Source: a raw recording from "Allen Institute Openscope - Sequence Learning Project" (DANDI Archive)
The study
Head-fixed mice on a running wheel passively watch three 2 s greyscale natural clips (A, B, C) while several visual cortical areas are imaged by two-photon microscopy. Random-order sessions come before and after training on the fixed sequence A-B-C. The project asks whether cortical neurons come to predict a learned sequence, and whether this is common to several areas.

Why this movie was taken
One recording of many, not selected for its content; a random-order session with no earlier training on record. Awake female mouse 688426 (141 days, Cux2-CreERT2;Camk2a-tTA;Ai93), primary visual cortex, 165 µm deep, 64 min into the session. GCaMP6f in upper-layer excitatory neurons brightens when a cell fires. Left: fluorescence. Right: same field as dF/F against each pixel's median in this clip, 0% black to +58% white; flickering speckle is noise. Pixels 1.2 µm; 142 frames over 59.32 s (about 0.42 s apart), each averaging 4 raw frames, so fast events are blurred. Motion-corrected by the authors; smoothed. Stimuli change every 2 s from 0.8 s; grey starts at -1.2, 6.8, 20.8, 32.8, 38.8 and 52.8-56.8 s (three in a row); B first at 28.8 s. Running is recorded mainly at about 33-42 s and 51-57 s; otherwise near zero.

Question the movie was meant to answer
Which cells change in fluorescence, when, and is there any relation to the clips, grey screen or running?

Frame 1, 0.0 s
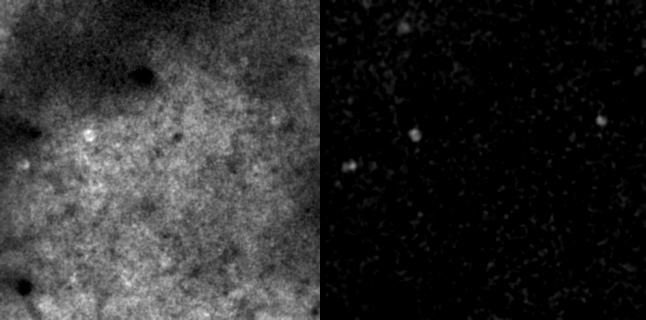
The system is a sheet of upper-layer excitatory neurons in primary visual cortex, almost certainly layer 2/3 at this depth. These cells receive visual drive relayed through layer 4, excite one another, and are held in check by local inhibitory neurons, which are unlabelled here. When a cell fires, calcium enters through voltage-gated channels and binds GCaMP6f, so fluorescence rises quickly and decays over several hundred milliseconds. In other recordings such layers fire sparsely. The movie can show which cells respond to clips, grey or running; as no training is on record, it serves as a baseline for later tests of sequence prediction.

The mouse is now still and facing grey, with the next stimulus due at 0.8 s. Most of the population is quiet, its resting indicator merging into a diffuse glow of somata and neuropil. Vessels lack indicator and appear as dark round profiles, while the broad dim region is probably shadowed by a vessel nearer the surface. A few soma-sized spots stand above their medians: a bright cell bordering the shadow, a distant isolated cell, a close pair and a fainter cell within the shadow. Their calcium could reflect spontaneous firing, a response to grey, or decay from the preceding stimulus; one frame cannot distinguish these.

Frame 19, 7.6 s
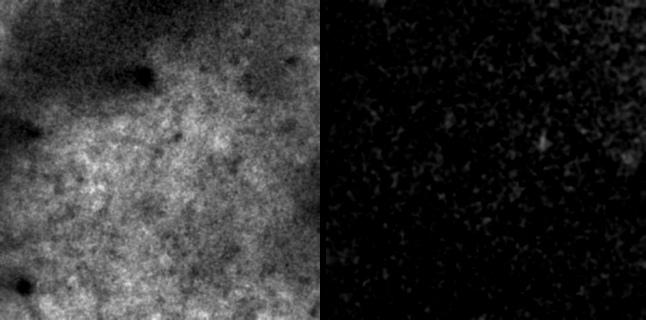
Small, changing groups of neurons fire in turn while most of the layer stays quiet, as expected of sparse coding in layer 2/3. Three cells burst late in grey, before any clip can act: the cell within the shadow flares at 0.4 s to become the brightest of all, the isolated cell peaks with it, and the cell bordering the shadow peaks at 0.8 s. The isolated cell and the close pair have faded by 1.3 s and the other two by 1.7 s, so decay from grey firing explains what remains as clip A starts.

Different cells brighten during A and during two showings of C. The second C recruits the strongest: a cell at the field edge is bright at 5.0 s, dips, and peaks at 6.7 s, while another is bright at 6.3 s. A spot smaller than a soma strengthens too, perhaps a dendrite in cross-section. The two showings of C share few strong cells, so a fixed response to C is not yet evident.

By 0.8 s into grey these cells are down to traces, leaving a weak cell and a faint diffuse rise, possibly neuropil. Loss of clip drive would explain this, but so would spontaneous bursts ending; repeats must decide. With the mouse still, running is an unlikely cause.

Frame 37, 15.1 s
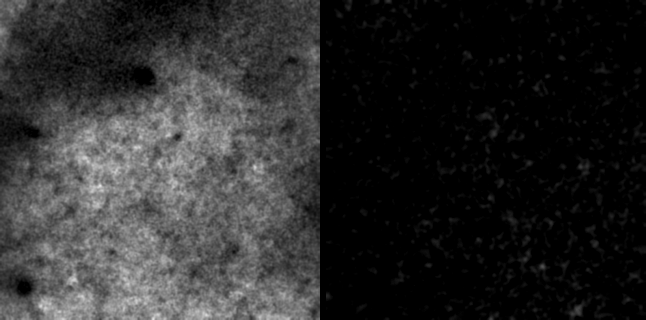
The layer keeps firing in brief, sparse bursts, and one neuron fires at a similar moment in two showings of clip A. Grey is not silent: a soma on the shadow's border fires at 8.0 s, 1.2 s after the screen went blank, and decays across the change to A. By 9.7 s, 0.9 s into A, the field-edge cell that fired in the last C is intensely active and stays so until 10.9 s. A soma in the cell-rich area joins strongly at 10.1 s with a weaker neighbour and is silent by 10.9 s, as GCaMP6f decay after a short burst allows.

The edge cell fades after 11.4 s, then brightens again at 13.9 s, 1.1 s into the next A, when a previously quiet soma also fires. That soma is a ring, because GCaMP fills cytoplasm but is largely excluded from the nucleus. The matching delay hints that a moment in A drives the edge cell, though its burst in C shows it is not selective for A. The strongest other cell fires at 13.0 s, only 0.2 s into that A, so it may have begun before it.

At 11.4 s the whole field falls about 6% below its median with its fine texture unchanged, so reduced neuropil activity is likelier than axial movement. Several somata fire together at 14.7 s, late in A, and by 15.1 s the layer is nearly quiet.

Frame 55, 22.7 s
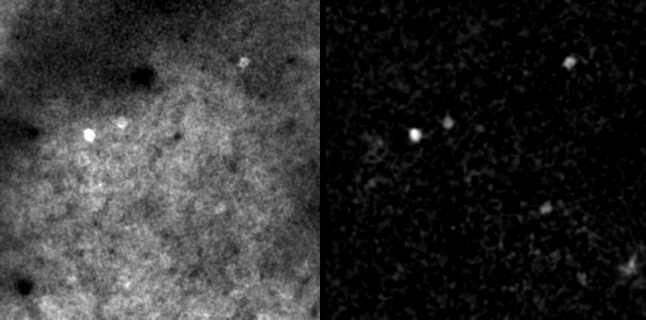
The layer stays nearly silent through clips A, C and A, then several neurons fire together in grey, so losing clip drive does not simply switch it off. During the clips only weak spots appear. One, at 17.7 s, is a soma 0.9 s into C that also signalled at 11.8 s, 1.0 s into the previous C, a first hint of a repeatable clip response. At 21.5 s, 0.7 s into grey, a soma beside the large vessel is briefly active.

The grey firing builds from 21.9 s. The cell bordering the shadow rises then and is saturated by 22.3 s together with its neighbour along the border; by 22.7 s the neighbour is fading while a ring-shaped soma and dimmer cells join. Because the bursts begin about a second before the clip at 22.8 s, that clip cannot cause them. A delayed response to the blank screen is plausible: the bordering cell was also active in the opening grey, and the neighbour fired 1.2 s into the second one. Yet the bordering cell stayed quiet in that second grey, so spontaneous co-activation through recurrent excitation, or a brief change in arousal, remains possible. No running is recorded here.

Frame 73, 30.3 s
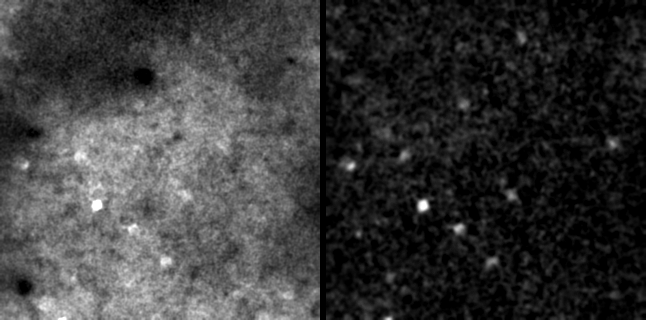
Clip B, in its first showing here, coincides with the broadest activity in the layer so far, carried by cells that take turns. The neurons that fired together in grey have faded within half a second of the next clip. A soma in the cell-rich area is already firing at 24.4 s, before the change to another C at 24.8 s, and then fires hardest at 25.2 to 25.7 s, so that change did not start it; it is down to a trace by 26.5 s. At 27.8 s the layer is almost silent.

A field-edge cell and the same cell-rich soma begin at 28.6 s, late in A, so B cannot have started them. At 29.0 s, 0.2 s into B, a soma near the lower vessel and one across the field are strongly active, early but possible for fast visual responses. A corner cell follows at 29.4 s, a lower soma at 29.9 s, and at 30.3 s another soma dominates with several weaker ones. Such a succession suits a clip whose content changes.

The diffuse signal climbs about 4% while the fine texture stays the same, so neuropil activity is likelier than axial movement. B may drive this group, but a rise in arousal before the later run could as well; repeats of B must decide.

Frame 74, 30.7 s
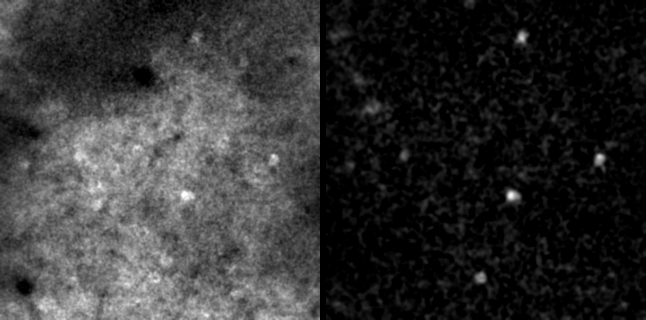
Late in clip B, firing passes from one small group of neurons to another rather than building across the layer. The soma that dominated at 30.3 s has no clear signal 0.4 s later, and two weaker neighbours fall silent with it, while the field-edge cell drops to a trace. Over the same interval a faint cell in the middle of the field becomes the strongest, another beside the shadow brightens, and two somata that did not stand out before begin to signal.

The dominant cell's loss is fast even for GCaMP6f, so its burst was probably short and already over. The diffuse signal falls too; a slight axial shift could add to that, but some cells hold or brighten in place.

At 1.9 s into B, the next stimulus cannot explain this turnover. Cells may be following B's changing content, or firing spontaneously. The diffuse fall weakens the idea of sustained arousal, though not of a brief fluctuation.

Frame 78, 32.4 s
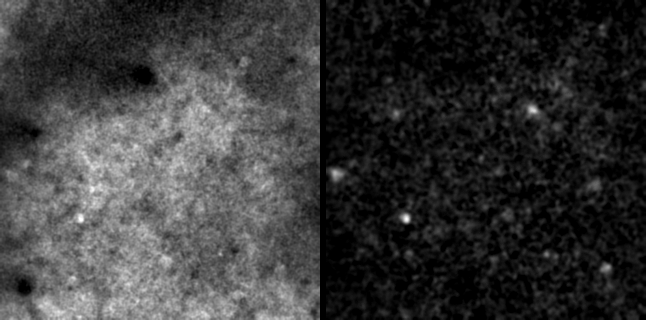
The layer swaps active cells almost frame by frame through clip C, which follows B, so B's broad activity does not carry over as a sustained state. The soma that was weak late in B peaks at 31.1 s, 0.3 s into C, while the strongest B cells are fading; since it was already signalling, the clip change need not have driven it. It is nearly silent by 31.6 s.

A different soma near B's strongest central cell peaks at 32.0 s, 1.2 s into C, and is almost gone at 32.4 s. The same soma signalled near this moment in earlier showings of C, at 11.8, 17.7 and 26.1 s, so one passage of the clip probably drives it, with a strength that varies between showings. A spot smaller than a soma stays bright from 31.1 to 32.0 s, so its calcium entry was probably repeated; it may be a dendrite of a deeper labelled cell in cross-section.

By 32.4 s other cells lead, and the diffuse signal jumps by nearly 5% in one step, to the level reached in B. Grey has not started, so it cannot be the cause, and the texture has not changed, so axial shift is unlikely. Arousal before the run due near 33 s is possible, as is clip content.

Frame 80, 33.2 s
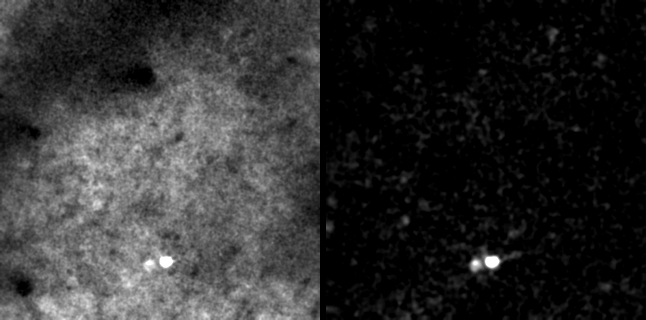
The layer's scattered activity gives way to intense firing in two neighbouring neurons as grey replaces C and running begins. At 32.8 s, as grey begins, a ring-shaped soma near the shadow is newly bright and several other cells signal, too early to be a response to grey. By 33.2 s nearly all have gone, including a small spot that had stayed bright, and the diffuse signal has dropped across the field.

The two neighbours were near baseline at 32.8 s. The stronger is now saturated, with a thin process, probably a dendrite, leading away from it. Brain movement at the start of running is a poor explanation: the fine tissue texture is as usual, and the stronger cell had already fired in the same place at 6.3 and 29.9 s while the mouse was still, so it lies in the imaged plane. Its filled look is what saturation of a strong signal would give. A rapid burst driven by grey onset, 0.4 s earlier, or by run-related arousal fits better. This one episode cannot separate those two causes, since both begin within about half a second.

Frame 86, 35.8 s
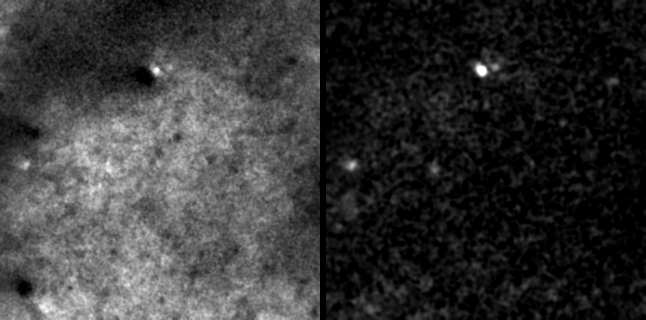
Two neurons fire in overlapping but separate bursts during grey, then the second showing of B finds different cells active, while running continues throughout. The stronger neighbour stays saturated until 33.7 s and has almost no signal by 34.5 s. Its partner saturates by 33.7 s and stays high until 34.9 s, then falls sharply as B begins. Each cell therefore follows its own spike train, and the partner probably kept firing through most of grey. Grey onset or arousal at the start of running could have triggered them.

Another soma is bright at 34.9 s, only about 0.1 s into B, and was already faint during grey, so the clip probably did not start its burst. It is nearly gone by 35.8 s, when a cell beside the large vessel is strongest, with a weaker neighbour. A field-edge cell that was active around the first B has strengthened too. The diffuse signal recovers from 35.3 s and reaches about 3% above its median by 35.8 s, as it rose in the first B, so B may drive neuropil, perhaps helped by running. Running has not broadly activated the imaged somata.

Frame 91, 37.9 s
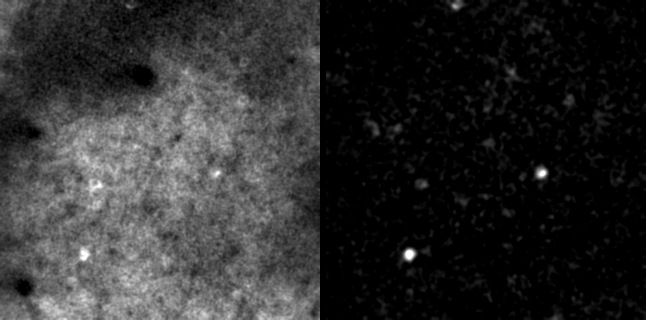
The close of clip B brings back the cells that closed its first showing. Two well-separated somata that signalled 1.9 to 2.3 s after the first B began, at 30.7 and 31.1 s, appear again at 36.6 s and peak at 37.0 s, 1.8 to 2.2 s after this B began. They overlap the change to C at 36.8 s, but they were rising before it, so B's last images probably drive them, with visual and indicator delay. The mouse ran this time and not before, so running is not needed.

Earlier in B the cell beside the large vessel dims at 36.2 s, brightens again at 36.6 s, weakens at 37.0 s and is almost gone by 37.4 s, so it probably fired a second burst. Two other somata, one central and one in a field corner, flare at 36.2 s and have largely faded by 36.6 s.

A ring-shaped soma in the cell-rich area first stands out at 37.4 s, 0.6 s into C, and two others at 37.9 s as it fades. One of these, near the lower vessel, also fired 1.2 s into the previous C, so clip content is again a likely cause. Firing still passes between small groups, and running does not recruit the layer broadly.

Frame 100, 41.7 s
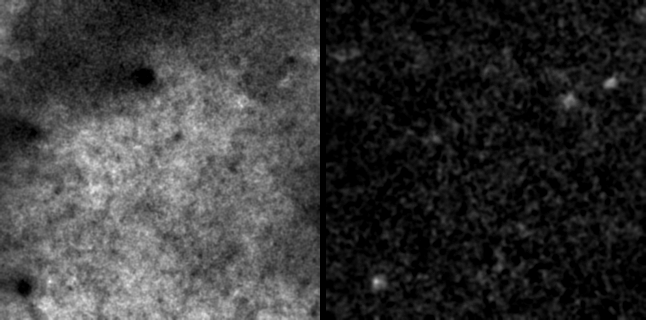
The layer fires briefly during grey and then hands over to other cells when B starts, while the mouse keeps running. A soma in the upper field fires at 38.3 s, 1.5 s into C, as it did 1.6 s into the previous C. The two strongest clip cells are silent by 38.7 s, before grey can explain their loss. Weak signals at the field margin and within the shadow persist only 0.3 s into grey.

By 39.5 s two well-separated somata, not evident at 39.1 s, are strongly active, with a weaker field-edge cell beside one of them; by 40.4 s they have decayed to traces, fitting short bursts. A delayed response to clip offset is possible, but the neighbouring pair from the previous grey does not return, so spontaneous firing remains as likely.

B begins at 40.8 s for the third time. At 41.2 s one of the two late-B cells fires early, with a ring-shaped soma and a cell near the lower vessel that was bright early in the first B. At 41.7 s other cells replace them, one of which also signalled about a second into both earlier showings. The diffuse signal, low late in grey, rises to nearly 4%, as it did in both earlier Bs. Three rises in three showings make B-driven neuropil the best explanation, perhaps amplified by running.

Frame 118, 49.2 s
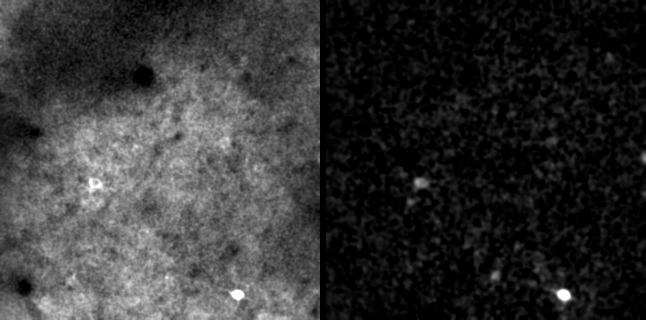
One neuron now marks the end of every B, the clearest sign of a clip response so far. B is shown three times in a row until 46.8 s. Its strongest late cell peaks at 42.9 s, 45.0 s and 46.7 s, and with the bursts near 30.7 and 37.0 s it has fired 1.7 to 2.2 s after the start of all five showings and in no other clip. A companion cell leads or joins it each time from the second B onward. The repeats come with the mouse running and still, so B's closing images, rather than locomotion or chance co-activation, probably drive them. In other V1 recordings, neurons likewise answer movies with brief, well-timed episodes whose size varies (PMC8397750).

A soma near the lower vessel is bright from 43.3 to 44.2 s, silent by 45.0 s, bright again from 45.4 to 46.3 s and decays by 48.4 s. The two bouts start 0.5 and 0.6 s into successive Bs, so they fit repeated drive by B, although it was weak or absent in earlier showings and its tail runs into C.

By 49.2 s, 0.4 s into the second of two Cs, a different soma is intensely active, and the ring-shaped cell that fired early in a previous C begins again. No running is recorded then to explain it.

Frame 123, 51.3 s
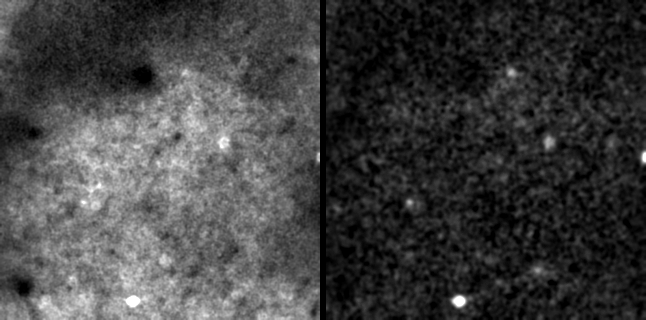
Several neurons now burst twice within about two seconds, so silence between frames need not mean a cell has dropped out, and C brings back some of its earlier cells. The intensely active soma fades by 49.6 s, flares again at 50.5 s, late in the same clip, and is gone by 50.9 s. Clip content could drive both bursts, but so could intrinsic or recurrent excitation. The ring-shaped cell peaks at 49.6 s, 0.8 s into C, and is almost silent by 50.1 s; it fired 0.6 s into an earlier C. A soma near the lower vessel joins it, as it did about a second into two earlier Cs, although the mouse is still now.

A soma near the lower field edge fires at 49.6 s, weakens, then returns at 50.9 s and is very strong at 51.3 s, spanning the change to a third C at 50.8 s. Another ring-shaped soma peaks at 50.9 s but was already faint before the change, so the new clip need not have started it.

By 51.3 s a cell at the side edge and weaker somata join, as the diffuse signal climbs to 7.5% above its median, the highest of the movie so far. That rise begins slightly before the clip change, and earlier Cs brought no consistent rise, so clip onset alone is not a sufficient cause; arousal around the coming run may contribute.

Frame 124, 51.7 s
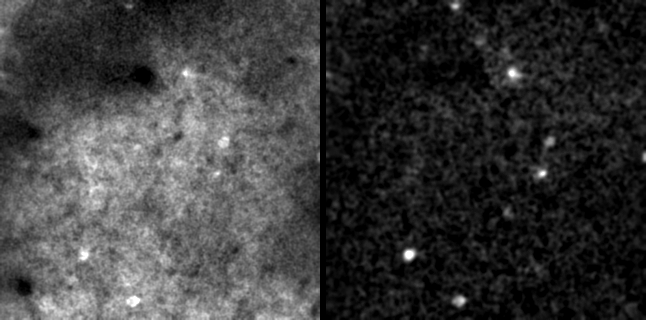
A set of neurons from an earlier showing of C returns together, about 0.9 s into this C, as running begins. The soma near the lower vessel, with only a trace at 51.3 s, is now the strongest, so it fired a rapid burst within this interval. A small central spot flares with it, a cell bordering the shadow strengthens, and another appears within the shadow. All four were active at 37.4 to 37.9 s, 0.6 to 1.1 s into an earlier C, in the same places, and the lower cell and the bordering cell also fired 0.8 s into the last C. Shared clip content therefore explains them better than a chance hand-over. The earlier match came during running too, but the last C was shown to a still mouse, so locomotion may enhance the response without being required.

The lower-edge soma drops below its 51.3 s peak but stays clearly raised, and the side-edge cell fades further; both fit GCaMP6f decay once spiking slows. The diffuse signal falls by nearly 3%, so the earlier rise was not a sustained effect of running. Tissue texture is as usual, so axial movement is not needed to explain the gains. Grey, due at 52.8 s, cannot be the cause.

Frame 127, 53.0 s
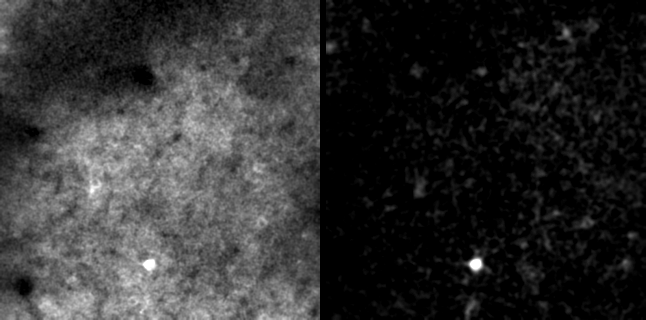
The layer's firing collapses before grey begins, and then one neuron dominates just after it starts, while the mouse runs. The lower-edge soma brightens again at 52.2 s, so its earlier decline was a pause between bursts. By 52.6 s it is only a faint ring, and the soma near the lower vessel, still strong at 52.2 s, has only a trace. Such losses are fast, but cells in this layer drop as steeply within one frame while the mouse is still, so the end of a short burst explains them. A soma in the upper field fires at 52.2 s, 1.4 s into C, close to its times of 1.5 and 1.6 s in two earlier Cs, and fades over the next second.

At 53.0 s, about 0.2 s into grey, a cell that had been silent during the last clips saturates. It is the partner of the neighbouring pair that fired at 33.2 to 34.9 s, also just after grey replaced a clip in a running mouse, and it lies in the same place. Grey onset combined with running could therefore drive it, though the grey at 38.8 s did not, even with some running. The diffuse signal falls by 5 to 8% across the field, as it did at that earlier grey onset; any slight texture change is too small to suggest that movement brought the cell into view.

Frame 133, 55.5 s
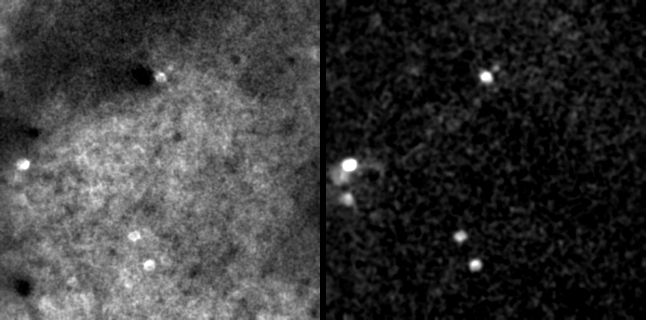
The layer keeps firing through unbroken grey while the mouse runs, so no clip is needed to recruit its cells, and several of them are the cells of earlier running greys. The dominant cell stays saturated until about 54.3 s, then dims only a little and is still bright at 55.5 s, so it must keep spiking. Its rim becomes visible again as it dims, so its filled look reflected saturation.

A soma in the field corner fires at 53.9 s and is down to a trace or less by 55.1 s, while a weak cell in the shadow lasts almost throughout. An edge cell builds from a trace at 53.9 s to saturation at 55.5 s, suggesting accelerating or accumulating bursts. A cell beside the large vessel joins at 55.1 s. By 55.5 s a central soma and a cell just below the edge cell appear together; these are the two well-separated somata that burst together at 39.5 s, in the previous grey, when the edge cell was active as well.

The diffuse signal, lowest at 53.4 s, recovers without a clip, so B is not its only driver. Run-related arousal acting on a recurrently connected set is plausible; in other work, running raises excitatory activity in V1 under a grey screen (PMC5030095).

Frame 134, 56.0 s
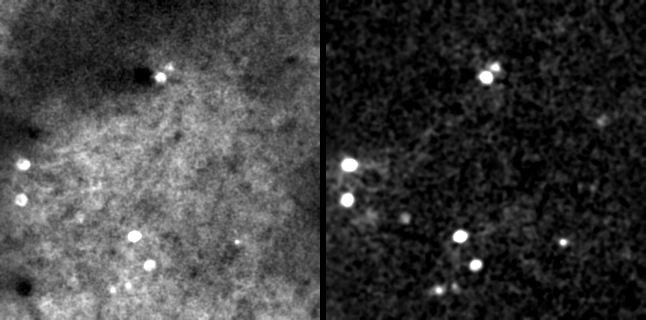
Several neurons now fire strongly together late in unbroken grey, instead of handing activity from one small group to another. Within 0.4 s the central soma and the cell below the edge cell, the two that burst together in the previous grey, both reach saturation, and the neuron that dominated since 53.0 s brightens again near them. The cell beside the large vessel strengthens, as does its faint neighbour, and a soma near the lower edge joins. The edge cell stays saturated, so its spiking probably continues.

No visual change occurs here, so the cause is more likely internal: recurrent excitation among these cells, arousal linked to the ongoing run, or both. The set remains sparse, and most somata stay quiet, so running is still not a general activator.

Widely separated cells brighten in place, which favours firing. The diffuse signal also rises, by 2 to 7% depending on the region, so neuropil takes part. However, the tissue texture departs from its usual pattern more than at any earlier time, so a brief axial shift may add to the gains. A far-side spot smaller than a soma, perhaps a dendrite, flares too, but it had already flared in place at 6.3 s in a still mouse.

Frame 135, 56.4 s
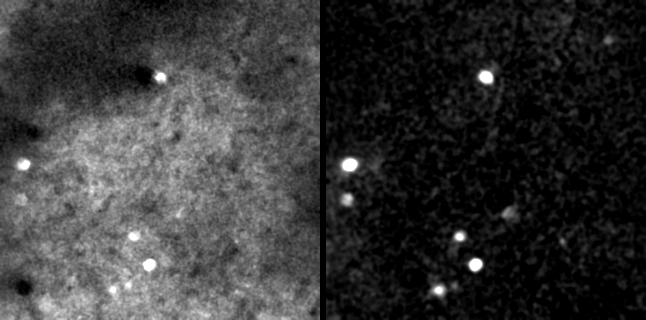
The co-active group breaks up within 0.4 s, each cell following its own course while grey and running continue, so whatever recruited them together did not hold them as one sustained ensemble. The edge cell and the cell beside the large vessel stay saturated, probably still spiking, and the neuron that has dominated this grey stays saturated as well. The central soma near it dims, and its partner below the edge cell falls to about half its signal. These drops are quick but could fit GCaMP6f decay after short bursts, given that saturation hides the true peaks.

The faint neighbour beside the vessel loses most of its signal, as do the small far-side spot and a weak soma, while the soma near the lower edge strengthens. The tissue texture moves back toward normal, which fits a brief axial shift adding to the 56.0 s gains. It cannot explain everything, since neighbouring cells change in opposite directions. A soma in the middle of the field is weakly active; it has usually signalled about a second into C, so it is not confined to that clip. Grey is unchanged, so this turnover is probably internal.

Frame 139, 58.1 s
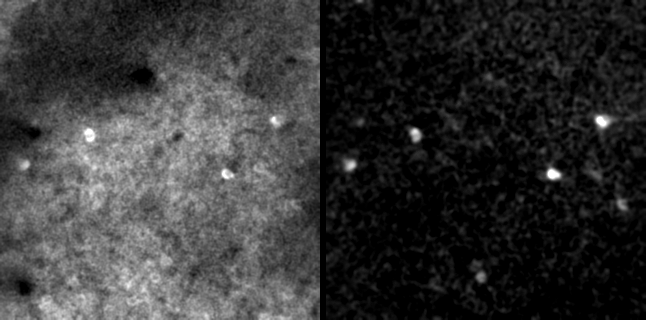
The layer falls almost quiet as the run ends, then recruits a different set of cells while grey is still showing. The cell beside the large vessel, saturated until 57.2 s, fades stepwise to a trace by 58.1 s, while the edge cell dims from 57.2 s but stays raised. This gradual dimming in place fits GCaMP6f decay after spiking slows. Falling arousal could contribute, but other cells were already fading before 57 s.

A neighbour of the lower soma glows from 56.8 to 57.6 s as that soma decays; the two are the same pair that fired as running began at 33.2 s. A soma on the border of the shadow builds from a trace at 57.2 s to a strong signal at 58.1 s, when two silent cells join abruptly, one with a probable short process, plus a weaker ring-shaped cell.

The border soma is the one that fired in the grey at 22.3 s, and it and the far isolated cell were both active in the opening grey. Those greys were also seen by a still mouse, so these cells may favour a blank screen at rest, while running recruits another set. Screen and mouse are otherwise steady, so falling arousal or spontaneous recurrent firing may set the moment.

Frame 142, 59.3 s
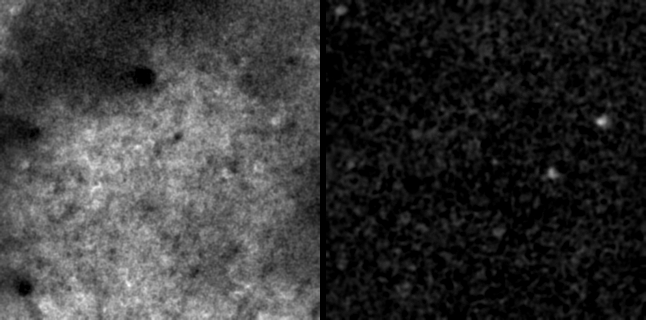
The still-grey group reaches a brief peak and then collapses around the change to B at 58.8 s, leaving the layer almost silent. At 58.5 s the soma bordering the shadow and the two recent recruits saturate, the ring-shaped cell brightens sharply and a central soma joins. By 58.9 s the ring-shaped cell has almost gone and the border soma has dimmed, only 0.1 s into B, too early for visual input to explain most of this. The two recruits persist, then fall to about half by 59.3 s, consistent with GCaMP6f decay after bursts. The older edge cell fades stepwise.

No strong newcomer appears 0.5 s into B, only a faint rise in the corner cell that joined several earlier Bs. That is compatible with earlier showings, whose most reliable cell fires near the end of the clip, after this recording stops. Clip-evoked inhibition hastening the quiet is a guess.

Across the movie, firing is sparse and brief, yet not random: B and C bring back their own cells at repeatable moments, and grey recruits one set at rest and another during running.

